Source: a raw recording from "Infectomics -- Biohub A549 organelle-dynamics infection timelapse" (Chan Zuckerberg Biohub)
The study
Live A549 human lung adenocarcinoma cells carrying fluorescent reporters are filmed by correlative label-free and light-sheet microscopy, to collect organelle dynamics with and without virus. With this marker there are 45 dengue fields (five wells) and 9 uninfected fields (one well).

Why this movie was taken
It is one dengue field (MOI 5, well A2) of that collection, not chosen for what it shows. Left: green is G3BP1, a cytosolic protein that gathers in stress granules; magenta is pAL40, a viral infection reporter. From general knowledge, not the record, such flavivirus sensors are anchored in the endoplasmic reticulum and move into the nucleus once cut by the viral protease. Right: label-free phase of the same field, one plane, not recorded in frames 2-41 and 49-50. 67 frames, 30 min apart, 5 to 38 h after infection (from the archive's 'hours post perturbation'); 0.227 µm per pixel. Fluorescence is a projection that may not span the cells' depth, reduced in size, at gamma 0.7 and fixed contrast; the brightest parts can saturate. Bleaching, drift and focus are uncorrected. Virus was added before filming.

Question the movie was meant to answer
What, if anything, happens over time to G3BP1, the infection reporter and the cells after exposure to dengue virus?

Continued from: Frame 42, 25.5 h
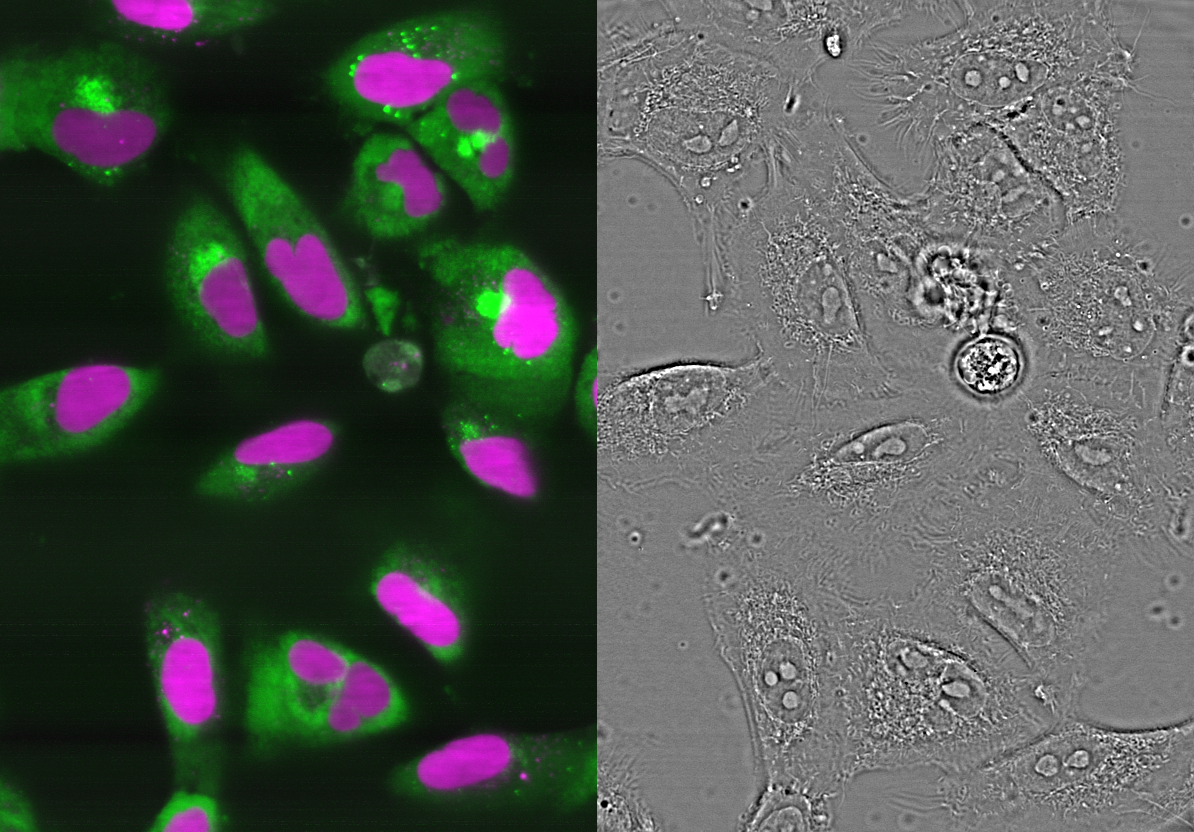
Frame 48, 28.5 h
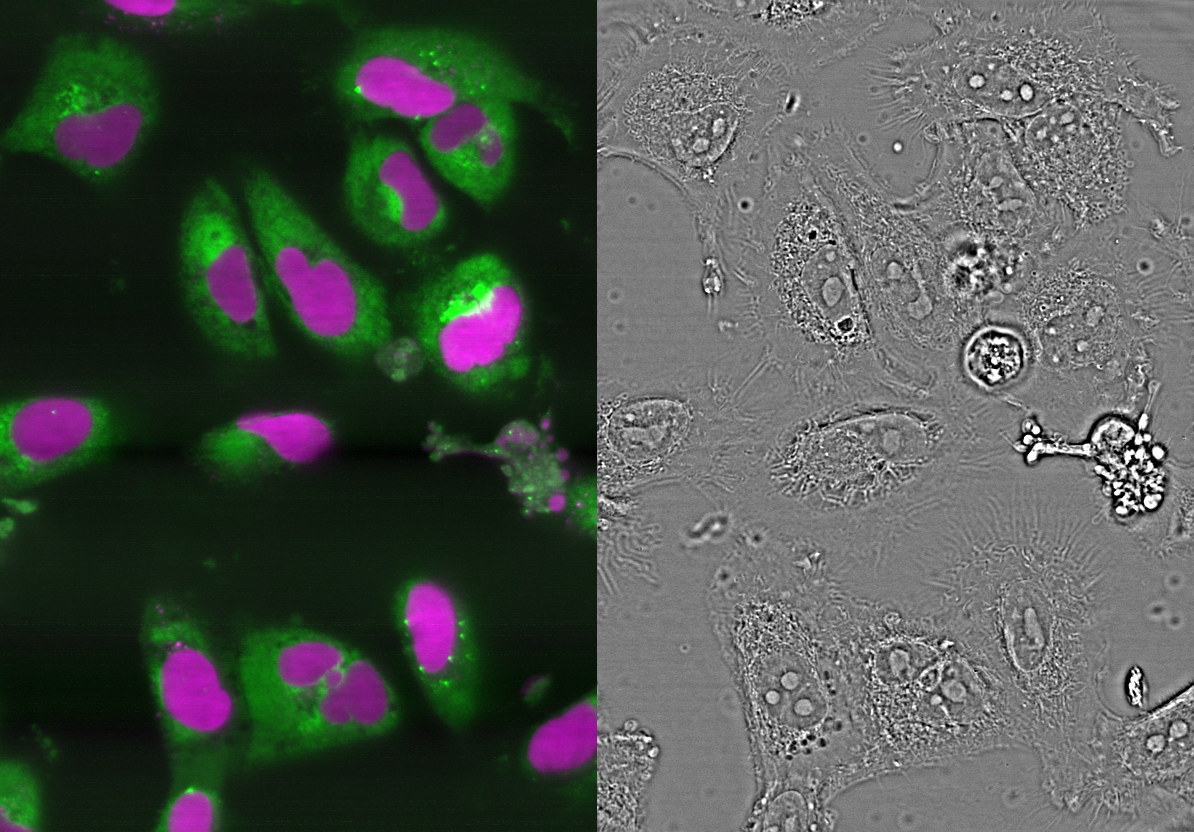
G3BP1 bodies are proving dynamic, and one cell carrying them has died. In the cell beside the corpse, scattered G3BP1 spots gathered into a compact juxtanuclear clump by 26.5 h. The cell was still spread at 27 h, but by 27.5 h it had rounded into blebs, several filled with pAL40, and it is now a ragged remnant. That speed and fragmentation fit apoptosis; the clump came first but need not have caused it.

Elsewhere the bodies remodel: the two-part nucleus cell has largely lost its bright foci, the upper-left patch has loosened into spots, and the strongly positive cell's round body has flattened against its nucleus. This weakens my emphasis on persistence and argues against inert aggregates, though focus may contribute. Discrete foci in a lower cell increased by 27.5 h, resembling stress granules, and many remain. The cell at the lower right edge also carried discrete G3BP1 foci at 26.5 h, before it moved partly out of view with its nucleus still intensely pAL40-positive.

Another lower cell filled with vacuoles or droplets from 26.5 h, then largely cleared them by 28.5 h while staying spread, so this change looks reversible.

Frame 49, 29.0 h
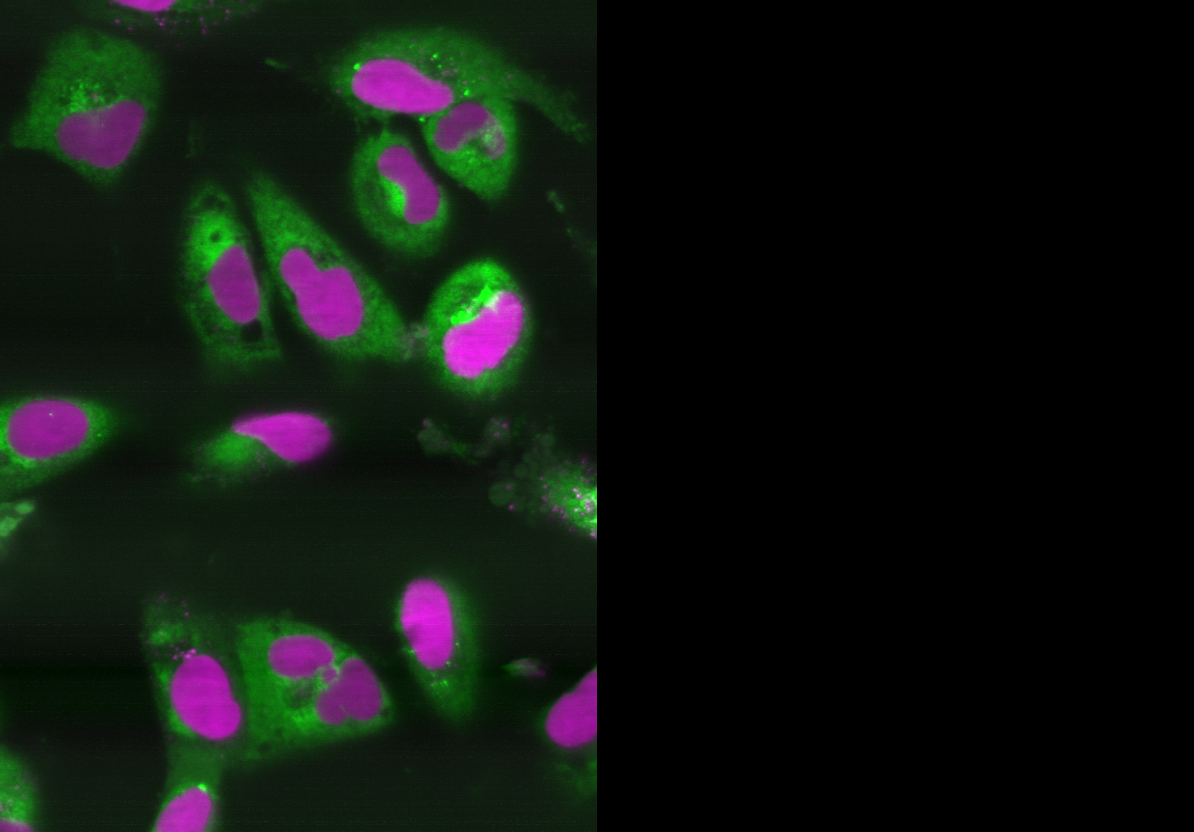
G3BP1 foci are thinning out in several living cells, so at least part of this assembly looks reversible. The lower cell with intense nuclear pAL40 has fewer, dimmer spots, mostly left at one end of its nucleus, and the upper-left cell's spotted patch fades into diffuse G3BP1. Stress granules dissolving as translation recovers would look like this, but spots drifting out of focus could too. The strongly positive cell's juxtanuclear body persists, though more uneven. Nuclear pAL40 stays high where foci fade, so sensor release and G3BP1 assembly remain uncoupled.

The left cell of the central elongated pair now has clear rounded holes in its G3BP1, matching the vacuoles or droplets phase showed there half an hour ago. The recently dead cell's remnant has dimmed and scattered, probably through leakage and detachment. Beside it, more of a G3BP1-rich cell with pAL40 puncta has entered from the edge; its nucleus is out of view, so its infection state is unreadable.

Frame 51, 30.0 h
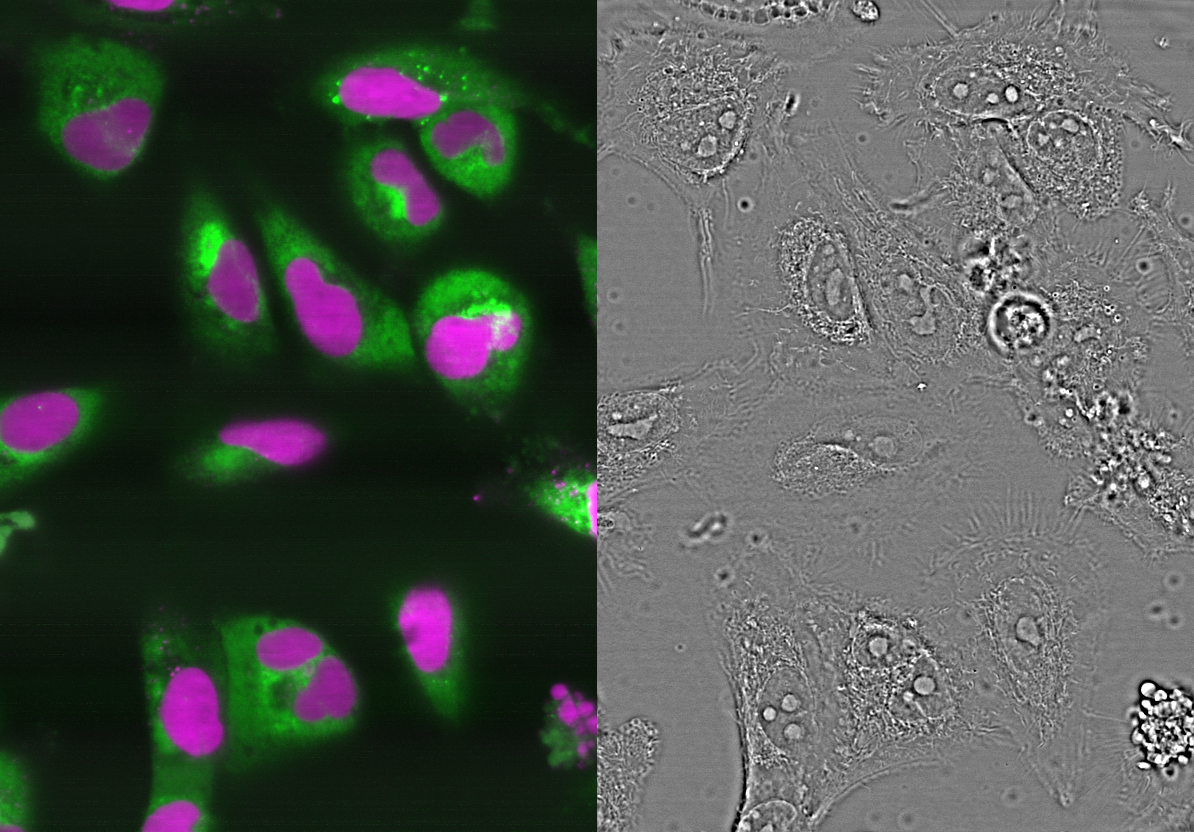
Another cell has died quickly. The cell at the lower right edge still held intense nuclear pAL40 in one smooth nucleus at 29.5 h. By 30 h it is a cluster of refractile blebs in phase, several filled with pAL40 and others with G3BP1, which fits apoptosis with loss of nuclear containment. It had carried discrete G3BP1 foci at 26.5 h, about three hours before the blebbing, so some condensation came first; whether foci persisted cannot be judged, because little of its cytoplasm stayed in view.

In living cells, G3BP1 moves in opposite directions. The lower cell has lost nearly all its foci yet stays broadly spread with strong nuclear pAL40, while the upper-edge cell's spots remain sharp. Focus alone is therefore a weaker explanation, and cell-by-cell dissolution more likely. The left cell of the central pair gathers G3BP1 into a bright juxtanuclear patch as its holes close. The strongly positive cell's body now lies over a deepening nuclear indentation, perhaps pressing on it.

The G3BP1-rich cell entering from the right now shows the edge of a strongly pAL40-positive nucleus, probably making it another responder.

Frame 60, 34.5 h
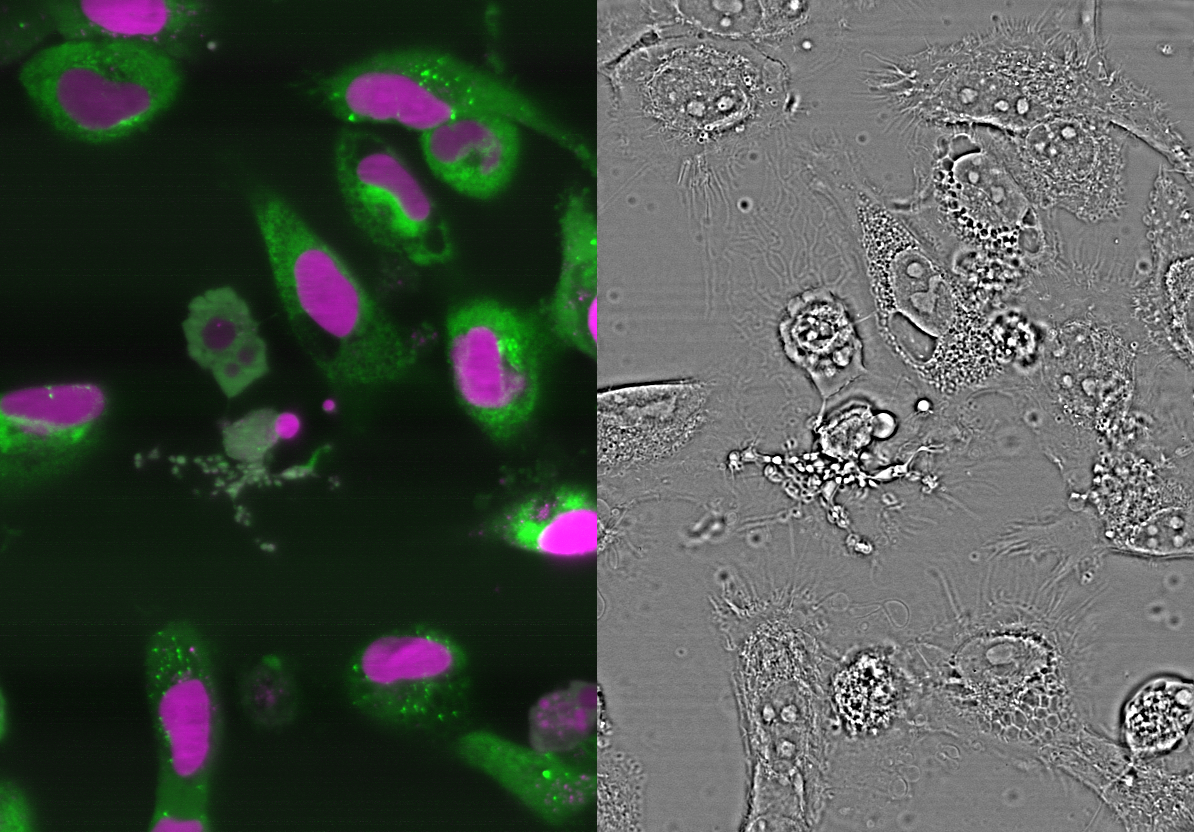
Cell death is accelerating and takes more than one form. The lower cell with two nuclear lobes, the product of the failed division, begins filling with vacuoles at 31 h and rounds by 31.5 h, when its nuclear pAL40 is already spilling into the cytoplasm. At 32 h pAL40 and G3BP1 are mixed throughout; it swells at 32.5 h, and by 33 h it has lost nearly all signal, leaving a granular corpse. That rapid emptying suggests membrane rupture. The left cell of the central pair and the slim cell below it instead bleb by 33 h, more like apoptosis, and the slim cell sheds pAL40-filled bodies and beaded remnants. The left cell had cleared its holes, then dispersed its G3BP1 patch by 31.5 h, so neither change meant recovery.

In survivors, the left-hand lower cell that had recovered from vacuolation gains discrete G3BP1 foci at 31 h and keeps them. The other lower cell, whose foci had gone by 30.5 h, becomes vacuolated from about 32.5 h and regains many foci abruptly at 34 h; a cell entering beside it also carries some. Loss and re-formation fit dynamic stress granules, perhaps cycling as translation stalls and resumes; focus could contribute. Phase shows vacuoles crowding the remaining central cell and two others, probably stress, though their fate is open. The right-edge cell's intense nuclear pAL40 confirms it as a responder.

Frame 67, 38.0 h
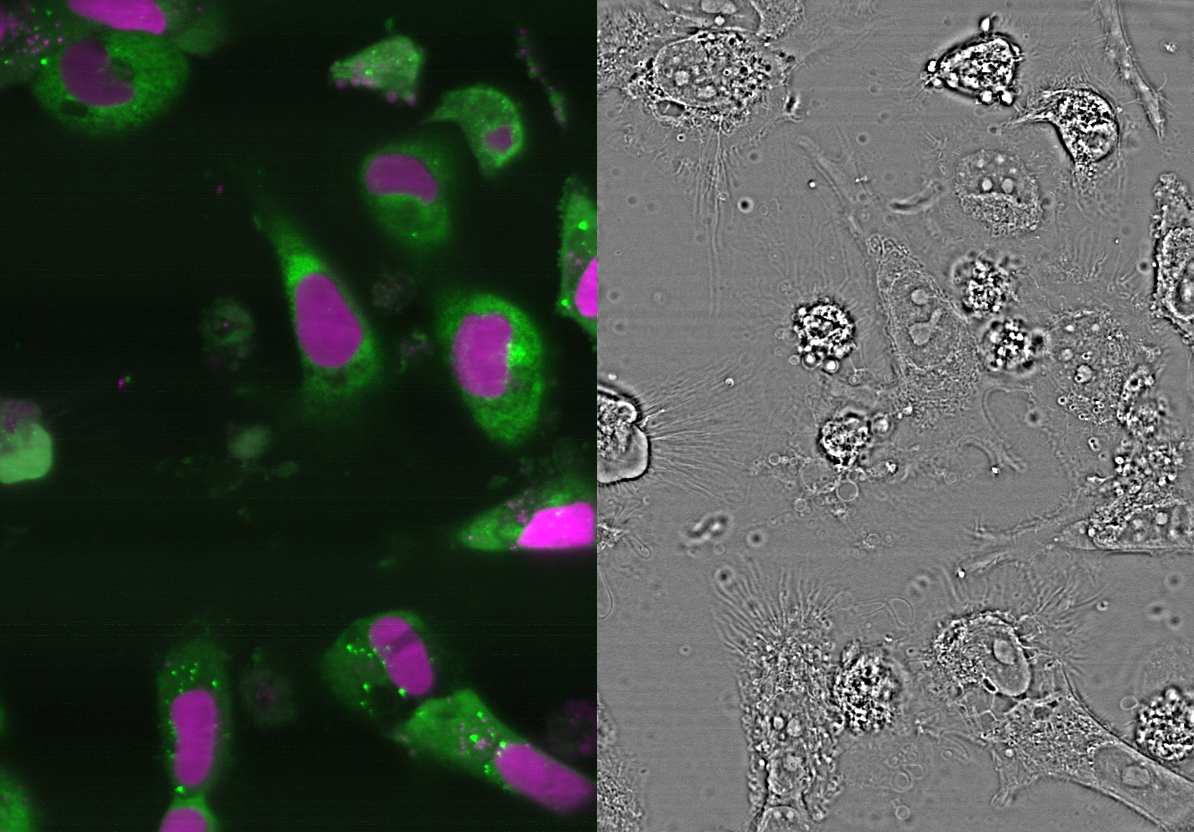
Death continues through the last hours, while some stressed cells recover. The upper-edge cell that carried G3BP1 spots blebs by 35 h, and its two-part-nucleus neighbour by 35.5 h; the neighbour keeps a small, compact pAL40-positive nucleus, fitting apoptosis. The two central corpses balloon into pale bubbles at 35 h and are nearly empty by 35.5 h, probably secondary necrosis as apoptotic membranes fail. At the left edge, a cell with strong nuclear pAL40 retracts by 37.5 h and by 38 h has a smooth G3BP1-filled bulge, its nuclear signal largely lost.

The vacuoles whose fate I left open clear in the central cell and the one above it, both still spread, so vacuolation need not commit a cell to death. In the lower cell they first enlarge into a foam-like sheet by 35.5 h, and several large ones remain at 38 h beside an intact nucleus. The upper-left cell now gains some.

G3BP1 remains cell-specific: foci persist or brighten in three lower cells, while the right-edge cell with the brightest nucleus loses its patch. Widespread nuclear pAL40, dynamic G3BP1 assemblies and death therefore coexist without a fixed order. Uninfected fields of the same experiment reach 38 h with dim nuclei, mostly diffuse G3BP1 and only rare dying cells, and a second dengue well repeats all three changes, so infection is the likely cause, although the controls come from one well.

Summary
Dengue makes its proteins on endoplasmic reticulum membranes. If pAL40 is a membrane-anchored sensor, viral protease should free it to enter nuclei, while G3BP1 reports host condensation when translation stalls. At 5 h pAL40 was mainly cytoplasmic and G3BP1 diffuse. The typical nuclear-to-cytoplasmic pAL40 ratio rose from about 0.8 at 5 h to 2 by 10 h and 5 by 14.5 h, including in cells that stayed in interphase. Cells kept dividing until at least 18 h, though one probably failed to separate at 12.5 h; another lost nuclear pAL40 at mitosis (11.5 h) and its daughters' nuclei refilled by 12.5 h, so the pool is largely soluble. G3BP1 first condensed briefly in one cell at 16 h and again at 18.5 to 20.5 h; juxtanuclear patches followed from about 21.5 h and scattered foci spread to more cells from 23 h. These assemblies appeared, dissolved and re-formed cell by cell. One cell blebbed at 19 h and collapsed by 19.5 h, a second at 22 h. Deaths multiplied after 27 h, mostly by apoptosis-like blebbing, but one cell rapidly emptied between 31.5 and 33 h, suggesting membrane rupture. At 38 h spread survivors with strong nuclear pAL40 sit among corpses.

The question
Largely answered at field level: nuclear pAL40 rises first (by 10 to 14.5 h), then G3BP1 condenses in a subset (from 16 h in one cell, several by 23.5 h), while deaths begin at 19 h and accumulate after 27 h. Within single cells the order is not fixed: some with intense nuclear pAL40 kept G3BP1 diffuse, and some died without visible foci. Two uninfected fields of the same experiment showed no lasting nuclear gain (ratio about 0.7 to 1.3), no juxtanuclear G3BP1 bodies and only rare deaths over the same hours, and a second dengue well repeated the nuclear gain, G3BP1 assemblies and corpses. Dengue exposure is therefore the likely cause, and imaging alone an unlikely one, although both uninfected fields come from one well. pAL40's mechanism is presumed, but an ER-anchored sensor of this type enters nuclei from about 8 h of dengue infection (PMC9640912). Whether the foci are stress granules is unproven, and missing phase in frames 2-41 hides the cell bodies during the reporter's rise.

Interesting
1. G3BP1 forms two kinds of assembly: large juxtanuclear bodies, one in a nuclear notch (25 h), and small scattered foci (16, 25.5 and 38 h). The bodies may be centrosomal or viral-membrane accumulations, the foci stress granules. The difference is fairly clear, the identities uncertain. Test: stain for TIA1, poly(A) RNA, double-stranded RNA and pericentrin; apply cycloheximide, which should dissolve stress granules.

2. Foci come and go while nuclear pAL40 stays high: one cell had them at 16 h, lost them by 16.5 h, regained them at 18.5 h and died at 22 h; a lower cell lost its foci by 30.5 h and regained them at 34 h. Dengue is reported to suppress stress granules (PMC5225315), so restraint may fail intermittently as translation stalls and resumes. Fairly sure of the cycling, since neighbours did not change in step; focus could contribute. Test: faster volumetric imaging with a translation reporter, with and without PKR or ISR inhibition.

3. Vacuoles or droplets filled some cells and cleared (one at 26.5-28.5 h, two more by 38 h), yet another vacuolated cell died and one kept large vacuoles to the end. This could be a recoverable membrane or lipid stress whose outcome varies. Clearing is fairly sure, contents unknown. Test: lipid, lysosome and ER dyes, scoring fate against uninfected cells.

